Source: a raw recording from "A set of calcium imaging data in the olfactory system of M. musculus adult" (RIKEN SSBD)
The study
In vivo two-photon GCaMP imaging of sensory neuron cell bodies, their axon terminals in olfactory bulb glomeruli, and mitral/tufted (M/T) cells. The collection was made to compare activity during nasal airflow (natural breathing, artificial sniffing or continuous flow) and during odors at several dilutions.

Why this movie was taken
It is one recording of a series with valeraldehyde or benzaldehyde under continuous or periodic airflow. Here the label is read as valeraldehyde 1:100 with continuous airflow in place of sniff pulses; the odor itself may be pulsed. Signal is from M/T cells, inferred to be dendrites in glomeruli; GCaMP variant not recorded. Both panels show the same 509 x 24 µm strip (0.66 µm per pixel, enlarged 3x). Top: fluorescence, gray, fixed contrast, lightly smoothed. Bottom: dF/F against the mean of 39-44 s, 4 µm blur: black no change, red +30%, yellow +80%, white +150% or more, blue -25%, cyan -50%. 395 frames, 0.106 s apart, each the mean of 3 scans, cover 39.0 to 80.8 s of an 81 s recording. Stimulus times are unknown. Motion, bleaching and detector offset are not corrected, so tissue shifts or focus changes can also appear as dF/F.

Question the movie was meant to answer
Does M/T fluorescence change during this recording under continuous airflow with valeraldehyde, and if so where, when and in which direction?

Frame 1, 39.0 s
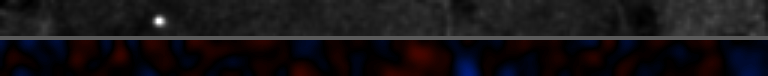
Mitral and tufted cells are the olfactory bulb's output neurons. Each usually sends one apical dendrite into a single glomerulus, where its tuft receives glutamate from sensory axons that share one odorant receptor. Juxtaglomerular interneurons shape that input, partly through inhibition, so an odor can excite one glomerulus's output cells and suppress another's. GCaMP reports the resulting calcium: spikes and synaptic drive raise it, while a fall means that ongoing activity has dropped.

Breathing normally packages odor into sniffs, and work elsewhere shows that many sensory neurons also respond to the pressure of airflow. Steady flow removes that rhythm, so this recording asks what valeraldehyde does to M/T calcium without sniff-locked drive.

For now the cells appear to be at baseline. Fluorescence is dim and fairly even along the strip, with brighter neuropil at one end, probably a better-labelled glomerulus, beside a dark gap that could be a vessel or an unlabelled border. The small, intense spot could be a strongly filled process or cell, or merely autofluorescent material. Weak rises and dips are scattered in small patches, including within the brighter neuropil, and look like noise or slight motion rather than a coordinated response. Because this frame belongs to the reference period, steady tonic firing would be invisible in dF/F.

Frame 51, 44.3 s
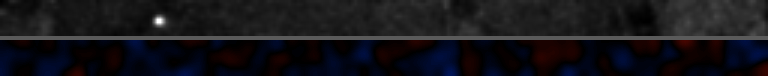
The M/T dendrites in the brighter neuropil probably fired a brief burst together, then returned to baseline. At 40.8 s their mean fluorescence is up by about 10% across nearly the whole patch, stopping near the dark gap, while the rest of the strip shows only patchy flicker. By 41.6 s it has fallen about 6% below reference, and by 44.3 s it is near zero again. The shared rise and sharp border support the idea that this is one glomerulus. In other work, external tufted cells, gap junctions and glutamate spillover synchronise tufts within a glomerulus, so a spontaneous burst is plausible; fluctuating airflow drive cannot be excluded without stimulus times.

The rise is only about three times this patch's usual fluctuation. The dip could reflect inhibition after the burst, but the reference mean includes the transient, which pushes quiet moments slightly negative. The gap and spot stay put, arguing against sideways motion, though not a brief focus shift. The reference period is therefore less quiet here than the first note implied.

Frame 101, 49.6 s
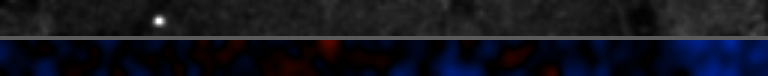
The putative glomerulus at the brighter end loses a little of its ongoing M/T activity, while a compact structure far from it, on the near side of the dark gap, fires brief bursts. The compact site rises at 45.6 s and again at 47.3 s, when it reaches about 27% over roughly 18 µm and brightens visibly in raw fluorescence while its neighbours stay quiet. That size and independence suit one cell body or a local dendritic cluster, perhaps a spontaneously bursting external tufted cell, although it lies at the strip's edge and slight motion could contribute.

The brighter neuropil lifts weakly at 46.6 s, then sits low from about 48 s and is down by roughly 8% over nearly the whole patch at 49.6 s, up to the dark gap. Elsewhere the dendrites show only mixed flicker, so bleaching is an unlikely cause. A drop implies there was tonic calcium to lose; periglomerular inhibition, weaker sensory drive or a pause between spontaneous bursts could each remove it. The burst within the reference period biases quiet moments downward and explains part of the dip, so sustained suppression is not established.

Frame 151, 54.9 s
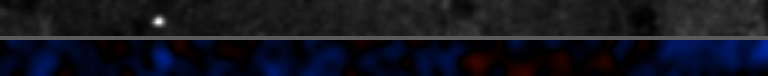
The small, rounded structure near the dark gap's near side fires another brief burst. It rises nearly 30% at 54.1 s over about 18 µm, after a weaker rise at 51.7 s, and is nearly back to reference by 54.9 s. Its neighbours do not follow, so it repeats the pattern seen at 47.3 s: one cell body or local dendritic cluster, perhaps an external tufted cell, bursting irregularly under airflow alone. It lies at the strip's edge, so a small tissue shift could also bring it into view; the slight dimming of the intense spot at 54.1 and 54.9 s keeps motion possible for this burst.

The brighter neuropil recovers almost to reference at 50.4 s, then wavers between reference and about 7% low, ending near 6% low at 54.9 s. Its tufts therefore fluctuate below reference rather than stay suppressed. This could be varying tonic drive or intraglomerular inhibition, but the burst-raised reference still accounts for part of it.

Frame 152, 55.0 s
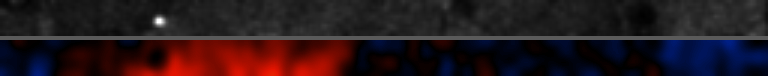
A second population of M/T dendrites, at the opposite end from the brighter neuropil, has abruptly become active together. Within one 0.1 s frame the calcium signal rises by roughly 15-20% on average, and more along one edge, over about 125 µm, a plausible span for one large glomerulus or two adjacent ones. It stops sharply toward the middle of the strip and fades past the intense spot into a much weaker flank, which could be a neighbouring glomerulus or out-of-focus light.

Such a fast, shared onset suggests tufts driven by a common sensory volley, probably amplified by external tufted cells and dendritic coupling. Odor onset is a candidate, but a spontaneous burst like the one at 40.8 s remains possible until we see how long it lasts.

The brighter neuropil stays about 7% low, so the excitation is not shared across glomeruli. The spot holds position and changes little relative to its own baseline, which argues against sideways motion and favours a non-responding or autofluorescent object.

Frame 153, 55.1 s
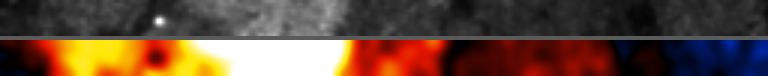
The odor-sized response is now unmistakable: M/T dendrites in the newly active region have gone from about +20% to at least +150% within one frame, and their raw fluorescence brightens clearly. Activity has also spread in steps. The flank beyond the intense spot reaches roughly +70-85%, with its own peak, so it is more likely a neighbouring glomerulus than out-of-focus light. The middle of the strip rises about 30% next to the main responder, then only about 10-15% farther on, with fairly abrupt borders between levels.

Such stepped amplitudes fit glomeruli with different receptor affinities receiving one sensory volley, although scattered light may add to the weakest rises. Strength and breadth far exceed the 40.8 s burst. In a repeat valeraldehyde recording, and in two with pulsed airflow, the same region switches on at 54.7-54.8 s, a timing that points to the programmed odor rather than to chance, although no stimulus marker confirms it.

The brighter neuropil stays about 6% low. Because it was already low before this onset, the response has not visibly inhibited it. The intense spot holds position, so motion is unlikely.

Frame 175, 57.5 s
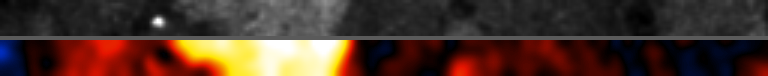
M/T dendrites are now being driven rhythmically, with a volley about every 0.6 s. The main glomerulus peaks at 55.3, 56.0, 56.5 and 57.1 s, each time at or above +150%, and relaxes only to about +115-120% between volleys. The flank follows the same beat with deeper swings, from about +100% down to +20-35%, and 57.5 s falls in one of these troughs. The adjoining middle locks to it too but adapts, from about +45% at the first volley to about +30%, while the farther middle drops from about +35% to near +20%.

Such timing means a periodic sensory drive. In recordings of the same field with pulsed airflow the brighter neuropil follows every air pulse even without odor, whereas here it showed no such rhythm before odor and now swings only about a quarter as much. Steady airflow carrying pulsed valeraldehyde is therefore the likeliest cause, though neither was recorded.

The compact edge structure joins about 0.2 s late, peaks near +85% at 55.6 s over roughly 20 µm and decays over more than a second with little locking, fitting one cell with a delayed burst. The brighter neuropil lifts to about +9% at 55.5 s, then returns near reference.

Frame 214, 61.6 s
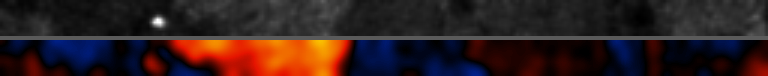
The M/T population follows six more volleys of the same train, then abruptly quietens. Peaks in the main glomerulus at about 57.7, 58.3, 58.9, 59.6, 60.2 and 60.7 s keep the 0.6 s beat without a pause; with the four before, they make ten volleys in about 6 s. Glomeruli adapt differently under this shared drive. The flank holds at about +85% per volley, the adjoining middle wanes from about +27% to +17%, and the farther middle grows from about +20% to nearly +30%, peaking up to 0.1 s after the flank. Receptor adaptation in some inputs and slow polysynaptic recruitment in others could produce this.

The brighter neuropil hovers near reference but dips by a few percent as the main glomerulus peaks. The same antiphase appears in a repeat recording, so brief interglomerular inhibition with each volley is possible, as is a small flow change. The compact edge structure follows the beat poorly, with small irregular rises, including about +18% at 61.0 s.

No volley follows 60.7 s. By 61.6 s the main glomerulus has fallen to about +40%, while the flank and adjoining middle are about 5% below reference. Loss of a periodic common drive, most simply the end of the odor train, explains this.

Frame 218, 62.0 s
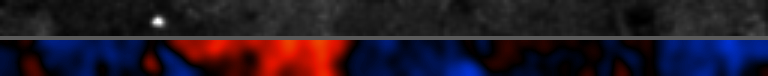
The main glomerulus is running down after its common drive ended. Calcium in its M/T dendrites falls steadily from roughly +40% to about +20% in 0.4 s, without a rebound and without the 0.6 s beat. That smooth halving, with a time constant near 0.45 s, suits calcium clearance and GCaMP decay after firing has largely stopped, and weakens the alternative of strong continued firing, though weak firing could persist. The fall is uneven: a small patch near one edge, already the weakest, reaches reference first, so its dendrites were perhaps less strongly driven.

The brighter neuropil now changes as well. From about 61.8 s it slides from near reference to roughly 11% below it, across the patch up to the dark gap, after the flank and adjoining middle had already dipped. Loss of tonic drive or delayed interglomerular inhibition could do this, but this glomerulus made dips of nearly that size before the response. The gap stays put, although a slight focus change remains possible. Elsewhere, the flank and adjoining middle remain about 5% low, and the farther middle fades to reference.

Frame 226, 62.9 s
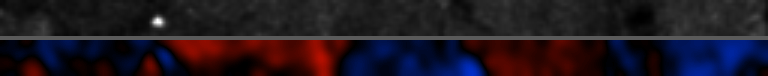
The main glomerulus keeps running down, but more slowly: M/T calcium needs about 0.8-0.9 s to halve again, from roughly +20% to +10%, after halving in 0.4 s before. This slower tail could be residual calcium and GCaMP unbinding, or weak continuing firing. The dendrites along its border with the adjoining middle stay highest, perhaps because they were driven harder or still receive input.

The farther middle has meanwhile become faintly active again. It was patchy around reference until 62.3 s, then rises broadly to about +5-8%. Because it rises while the main responder decays, it is unlikely to be scattered light. It may have its own drive, or be rebounding from inhibition; a slow focus drift remains possible.

The adjoining middle stays about 5% low. The site of the compact edge structure, at its boundary with the rising region, is lower still, at about -12 to -18%, perhaps a bursting cell now quieter than in the reference period. The brighter neuropil remains about 10% low, while the flank drifts toward reference.

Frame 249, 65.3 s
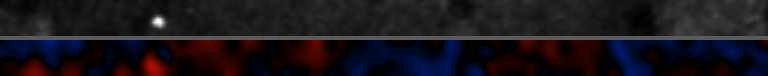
The M/T network is settling towards baseline, with no new coordinated response. The main glomerulus loses its remaining calcium slowly, going from about +10% to a patchy +3-4%. This nearly flat tail fits slow calcium clearance or weak residual firing. The farther middle also fades into patchy flicker by 65.3 s, so its late activation was weak and brief.

Lowered activity lifts as well. The brighter neuropil stays 6-10% low through 64.1 s, then recovers to about 2% low by 65.3 s. The site of the compact edge structure deepens to roughly -20% at 63.5-63.8 s and is near reference by 64.8 s. As this is where the cell burst before and during the odor, a pause in its firing, or local inhibition wearing off, is one guess.

A persistent paired rise and dip beside the intense spot shows that the tissue moved by nearly 1 µm during the odor train. Small changes at contrast borders therefore need caution, but so slight a sideways shift cannot produce the large, even changes across whole glomeruli.

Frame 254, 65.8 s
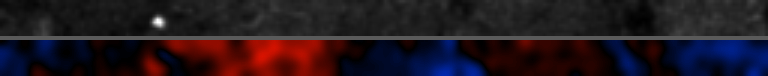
The main glomerulus's M/T dendrites are being excited again, weakly: calcium climbs across the territory from about +3-4% at 65.4 s to about +15% by 65.8 s, slightly more in the half nearer the adjoining middle. This reverses the decay and is several times the usual flicker, so new firing is likely. The ramp takes about 0.3 s, against the near single-frame jump of the odor response, and reaches barely a tenth of it, suggesting a spontaneous tufted-cell burst or a trace of residual odor. The flank beyond the intense spot does not join, although it followed every volley of the train, so a returning odor pulse is unlikely.

The brighter neuropil moves from about 2% to 7% low, which is within its ordinary wavering and needs no inhibition from the main glomerulus. The adjoining middle stays a few percent low, with the compact edge site sinking to about -10%.

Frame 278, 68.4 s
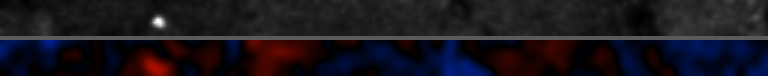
The renewed excitation of the main glomerulus was a brief burst and did not restart the odor train. Calcium in its M/T dendrites falls from about +15% at 65.8 s to about +5% by 66.6 s. It lifts weakly to about +10% at 67.5-67.8 s, mainly in the half nearer the adjoining middle, and is patchy again by 68.4 s. Small, repeated rises on a slightly raised baseline, more than a second apart, fit intermittent bursting by a few tufted cells, perhaps sustained by residual odor or dendritic coupling. None of them carries the 0.6 s beat.

The flank stays at reference throughout, so there is little sign of shared drive. The brighter neuropil stays about 5-10% low, apart from a near-reference moment at 67.9-68.0 s while the main glomerulus is still raised, which argues against simple reciprocal inhibition. The compact edge site stays about 10-15% low, lifting briefly at 67.9-68.0 s; reduced firing or a slight tissue offset could explain it.

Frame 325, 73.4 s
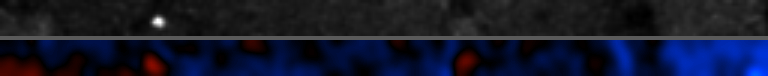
The M/T network idles until about 73.1 s, and then the brighter glomerulus abruptly starts to lose its ongoing activity. Up to then the main glomerulus makes two more small bursts, about +10% at 68.7 s and up to +10% in its half nearer the adjoining middle at 71.1 s, on a baseline only a few percent up. The brighter neuropil wavers around 5% low. From 73.2 s it falls smoothly, reaching about 18% low across its whole patch by 73.4 s, while the main glomerulus dips to about 5% below reference.

Repeat recordings of this field show the same fall about 18 s after odor onset, with either odor. Where airflow was pulsed, the airflow rhythm stops at that moment. The end of nasal airflow is therefore the likeliest cause, which would make this glomerulus one that airflow keeps tonically active. In other work, plugging a nostril lowers resting glomerular calcium (PMC13116878).

The compact edge structure does the opposite: its site is about 12% low until 72.7 s, rises from 73.0 s and is about 12% up at 73.4 s, probably another burst. The intense spot does not move, so sideways motion is not the reason.

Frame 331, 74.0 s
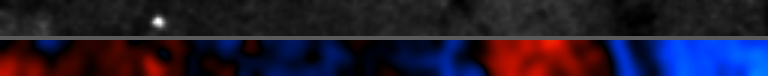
As the brighter glomerulus loses its drive, the farther middle, on the other side of the dark gap, becomes active on its own. Calcium in its M/T dendrites climbs from reference at 73.4 s to about +20% by 74.0 s across roughly 80 µm, and raw fluorescence brightens too. This even rise with fairly sharp borders supports a separate glomerulus. The main glomerulus stays about 5% below reference, so the odor pattern is not being repeated. The flank rises later and more weakly, to about +6%.

The rise starts about 0.3 s after the neighbour's fall, and the same pair of changes recurs in repeat recordings. It therefore looks like a response to the end of airflow: perhaps rebound firing, or release from inhibition that airflow-driven glomeruli had imposed. Which of these applies is a guess.

The compact edge structure peaks at 73.4 s, then fades as the region beside it rises, so it could belong to a cell that bursts early, though its link to this glomerulus is unproven. The brighter neuropil sinks to about 26% low. The intense spot stays in place, arguing against sideways motion; a focus shift is less likely given the smooth, repeatable time courses.

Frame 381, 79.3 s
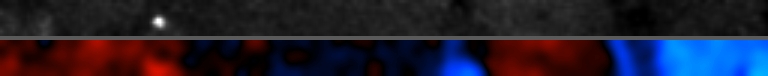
The M/T network settles into a new steady state, most simply its resting pattern without airflow. The brighter neuropil completes its fall, reaching about 33% below reference by 75.9 s and then holding. The whole decline follows a time constant near 0.55 s, close to the main glomerulus's decay after odor, as expected when firing stops and calcium clears. The farther middle peaks near +29% at 74.4 s, then relaxes to about +13% by 75.7 s and +10% by 79.3 s, a transient release followed by weak sustained firing. The flank rises to about +15% by 74.8 s and stays about 10% up. The compact edge site sinks to about -23%, so its spontaneous bursting has probably lost its drive too, apart from a brief partial lift at 76.4 s.

The same falls and rises appear in repeat recordings at the same delay from odor onset, and the intense spot stays within a fraction of a micrometre through the change. Tissue displacement is therefore a poor explanation, although a small focus change could still add to the borders. The main glomerulus stays about 5% below reference, so nothing resembles another odor response.

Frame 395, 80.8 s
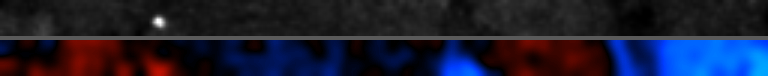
The M/T network ends the recording in the same steady state, without another coordinated response. The main glomerulus sits about 5% below reference, so its strong excitation has left no raised calcium. The brighter neuropil holds about 31% below reference and the compact edge site about 20% below, with unchanged borders, while the farther middle and flank stay roughly 10% up. Such stability fits a bulb deprived of airflow: glomeruli with tonic airflow drive stay low, and a few others remain slightly released.

M/T calcium therefore changed twice. Between 55.0 and about 61 s the main glomerulus was strongly excited, with weaker activity in its neighbours, in one train of ten volleys about 0.6 s apart, probably pulsed valeraldehyde. From 73.2 s activity fell in one glomerulus and rose in others, probably because airflow stopped. Stimulus records are needed to confirm both, and no clear odor-evoked suppression is established.

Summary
Mitral and tufted (M/T) cells send apical dendrites into glomeruli, where sensory axons sharing one receptor excite them and interneurons and coupled tufted cells shape the response. Their GCaMP calcium tracks this activity.

Before 55 s, under steady airflow, the glomerulus at the brighter end wavered by up to 10% and a compact edge structure burst several times. At 55.0 s, dendrites across about 125 µm at the opposite end rose together, reaching at least +150% by 55.1 s; the flank rose to about +100%, and the middle regions by 35-45%. They then followed one train of ten volleys about 0.6 s apart, ending at 60.7 s. Calcium decayed with a time constant near 0.45 s and then slowly, with small bursts in the main glomerulus at 65.8-71.1 s. From 73.2 s the brighter neuropil fell to about -33%, while the farther middle rose to nearly +30% and relaxed, and the flank rose by 10-15%. This pattern held to the end, probably because airflow had stopped.

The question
Yes: M/T fluorescence changes, in both directions. It rises strongly in one glomerulus-sized territory and more weakly in its neighbours from 55.0 to about 61 s, with 55.1 s showing the onset and the rhythmic swings through 60.7 s showing the drive. A repeat recording gives the same train at nearly the same time, and with benzaldehyde the flank instead falls after a brief onset response, so valeraldehyde, probably pulsed, is the likeliest cause.

Activity also falls, in the brighter neuropil from 73.2 s. The fall recurs in all five other recordings checked, about 18 s after odor onset, and in those with pulsed airflow it coincides with the end of the airflow rhythm. It is therefore probably loss of airflow drive rather than odor-evoked suppression or displacement. The small dips after odor, to about -11%, remain unassigned. Stimulus times, an odor-free recording and a motion reference would settle the rest.

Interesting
1. Odor volleys repeat every 0.6 s although airflow is labelled continuous. The brighter neuropil, which follows air pulses in other recordings, has no such rhythm before odor and only a weak, opposite-phase one during it. Pulsed odor in steady flow is likely, and brief inhibition with each volley possible. Confidence is high for the rhythm, moderate for its cause. Recording odor concentration and airflow would test it.

2. Glomeruli adapt differently to one train. The adjoining middle wanes from about +45% to +17% per volley, the flank holds near +85%, and the farther middle, after a strong first volley, recovers from about +20% to nearly +30%. Receptor adaptation and polysynaptic recruitment could explain this; confidence is moderate. Simultaneous sensory-axon imaging would separate them.

3. Opposite changes follow the presumed end of airflow. One glomerulus loses calcium from 73.2 s, and the farther middle rises 0.3 s later. Tonic airflow drive in one glomerulus and release or rebound in another is a reasonable reading. Confidence is high that the change is repeatable, low for the inhibition. Stopping airflow without odor, with and without local GABA-receptor block, would test this.

